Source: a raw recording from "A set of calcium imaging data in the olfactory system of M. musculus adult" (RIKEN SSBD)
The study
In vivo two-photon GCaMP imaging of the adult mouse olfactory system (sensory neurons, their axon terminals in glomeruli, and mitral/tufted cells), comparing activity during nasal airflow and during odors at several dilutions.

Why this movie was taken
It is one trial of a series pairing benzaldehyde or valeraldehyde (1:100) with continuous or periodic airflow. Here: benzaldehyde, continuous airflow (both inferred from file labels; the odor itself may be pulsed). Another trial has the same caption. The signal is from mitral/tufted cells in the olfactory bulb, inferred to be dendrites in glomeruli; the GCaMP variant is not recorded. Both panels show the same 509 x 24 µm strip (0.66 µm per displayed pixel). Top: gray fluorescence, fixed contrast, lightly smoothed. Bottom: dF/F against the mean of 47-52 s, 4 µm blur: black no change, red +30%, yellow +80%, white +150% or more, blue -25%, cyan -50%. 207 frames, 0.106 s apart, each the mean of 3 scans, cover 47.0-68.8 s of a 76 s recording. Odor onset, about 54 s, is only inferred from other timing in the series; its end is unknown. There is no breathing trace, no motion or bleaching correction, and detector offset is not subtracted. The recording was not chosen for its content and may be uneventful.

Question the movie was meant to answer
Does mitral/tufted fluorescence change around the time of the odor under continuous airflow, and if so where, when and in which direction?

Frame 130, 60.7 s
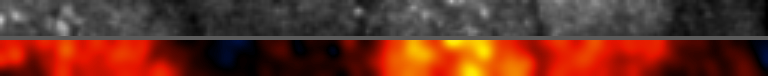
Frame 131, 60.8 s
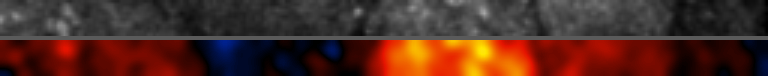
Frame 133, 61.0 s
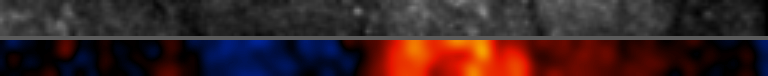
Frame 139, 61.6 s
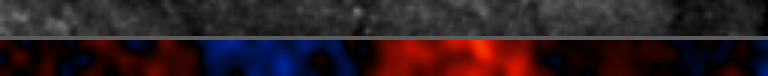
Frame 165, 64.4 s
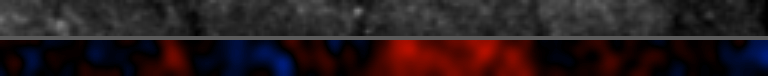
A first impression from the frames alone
One glomerulus-like territory stays active for about 6 s after the last volley and partly recovers on the way down. After the tenth volley the other territories drain within about 0.5-1 s. This one falls to about 18% at 61.6 s, climbs back to about 30% by 62.8 s, holds near 25% until 63.9 s, then fades until about 67.5 s. The same tufts drained quickly between volleys, so slow indicator decay is a poor explanation. The re-rise implies renewed or continuing drive. Inference: residual odorant on a sensitive receptor, slow receptor-neuron afterdischarge, persistent dendritic depolarization or rebound after inhibition. Lingering is reported in the second continuous-airflow trial but not in the periodic-airflow trial, which suggests that the airflow regime shapes offset dynamics.

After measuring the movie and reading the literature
One smell-map unit stays active after benzaldehyde ends
In both trials with benzaldehyde in steady airflow, output-neuron branches in one territory of one mouse's olfactory bulb stayed active for at least six seconds after the last rhythmic odor response, while neighboring territories that had also responded fell to near or below their resting level within about two seconds.

The mechanism cannot be tested here: there is no receptor-axon signal, odor trace or stimulus record, and one periodic benzaldehyde trial. What can be tested is whether the tail exists and where.

In 2 of 2 trials with benzaldehyde in continuous airflow, territory C stayed active after the last rhythmic response. In the main movie its signal at 61.3-64 s was 0.68 of its late-odor level, against -0.16 to 0.10 in the other four territories. It took 6.1 s to reach a tenth of its last peak; the others took 0.5-1.7 s. In 129 the ratio was 1.03, against -0.20 and -0.74 in the two neighbors still responding; D and E were already below baseline. C had not returned by the end of that movie, so six seconds describes only one trial.

Averaging three scans and blurring by 4 µm cannot make a tail lasting seconds. The excerpt ends at 68.8 s and hides the end of the tail in 129. Display scaling affects percentages but not timing. Grain, border and registration are stable, and C is not saturated. Slow indicator decay is unlikely, because C lost 51-60% of each peak in 0.32 s between pulses.

The reported recovery is weaker. The quoted rise compares a low frame with a high one; after 0.42 s smoothing it disappears in the main movie and is 62% to 74% in 129. Both tails are still bumpier than a steady decay plus resampled noise, although for the main movie this is marginal (p 0.02) if noise scales with signal. No rhythm was significant.

The four other trials lack the tail but say little. Valeraldehyde barely drove C (color +3 to +4%), so I do not claim odor specificity. In periodic airflow benzaldehyde suppressed C after one transient, so nothing remained to outlast the odor. The inference that airflow shapes the offset is therefore untested; airflow may instead change the response itself, on 1 trial, with order and basal state uncontrolled.

My leading account, inferred, is slowly ending sensory drive to this glomerulus, suggested by the ramp of C through both trains. Self-sustained firing is a close rival, favored by the bumps in 129. Suppression in periodic airflow argues against lingering odorant alone.

The kind of event is known. The nearest paper I opened, PMC8059884, describes glutamate increases on mitral/tufted dendrites that return slowly after odor, varying by glomerulus and odorant. What is left is a two-trial calcium example under continuous airflow. The likely source paper was not available and may already plot it.

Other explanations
1. Self-sustained glomerular or mitral/tufted firing after input stops (about 0.3). For: bumps in 129 exceed every noise model, appear in both halves of C (r 0.87) and not in neighbors (r -0.31 to 0.07). Against: the halves already correlate at rest (0.74), so part may be shared noise; bumps are weaker in 128; no significant rhythm (p 0.12 and 0.50).

2. Rebound after inhibition or an OFF response (about 0.1). Against: C is excited and ramping before the tail, without a preceding dip below baseline. Hidden inhibition is untested.

3. Slow indicator decay or calcium extrusion (about 0.07). Against: 51-60% loss in 0.32 s between pulses in 128, and non-monotone tails. For: a slow calcium component after a long train cannot be wholly excluded.

4. Focus, motion or bleed-through (about 0.03). Against: stable grain and border, confinement, no tail in driven neighbors.

5. Airflow regime sets the offset tail (the first reader's inference): not tested. In 130 C fell during odor (0.074 versus 0.129 at rest), so there was no excitation to outlast. Trial order and basal state also differ: C's airflow rhythm is SD 0.027 in 130 and 0.004 in 135.

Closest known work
Nearest opened: PMC8059884 (passages). Glutamate imaging on mitral/tufted dendrites in mouse glomeruli, with 'prolonged increases that returned slowly to baseline after odorant offset' and slow 'facilitating' rises that differ by glomerulus and odorant. Same: glomerulus-specific tail and build-up. Differs: glutamate rather than calcium, 2 s inhaled odor rather than pulses in continuous airflow. What is left as new is only this setting, in 2 trials.

Others:
- PMC4219419 (opened, passages): mitral cells show slow rise and decay and occasional off responses; no off responses detected in almost 1000 external tufted cell-odor pairs.
- PMC3578271 (opened, passages): OFF responses in 3% of responding juxtaglomerular cells and 2% of glomerular regions; these begin at offset and do not continue an ongoing response.
- Matsumoto et al. 2009, 'Odor-induced persistent discharge of mitral cells in the mouse olfactory bulb': title only, in the references of PMC8059884.
- Patterson et al. 2013, odor representations that 'persist as an odor afterimage' (PMC3761593): not in the open collection; title only.
- PMC4254087 (abstract only): long mitral bursts, asynchronous between neighbors.

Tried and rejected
- Re-rise in 128 as a firm event: gone after 0.42 s smoothing.
- Odor specificity from valeraldehyde trials: C was too weakly driven there to support it.
- Regular rhythm in the tail: p 0.12 and 0.50.
- Exponential fits hit the offset bound, so time constants are not used.
- Motion or focus: rejected. One registration estimate in 135 was a failed match; baseline matching put C within 1 pixel in all six movies.
- Decline of D after odor as odor inhibition: its baseline varies from 0.125 to 0.512 between trials and drifts.

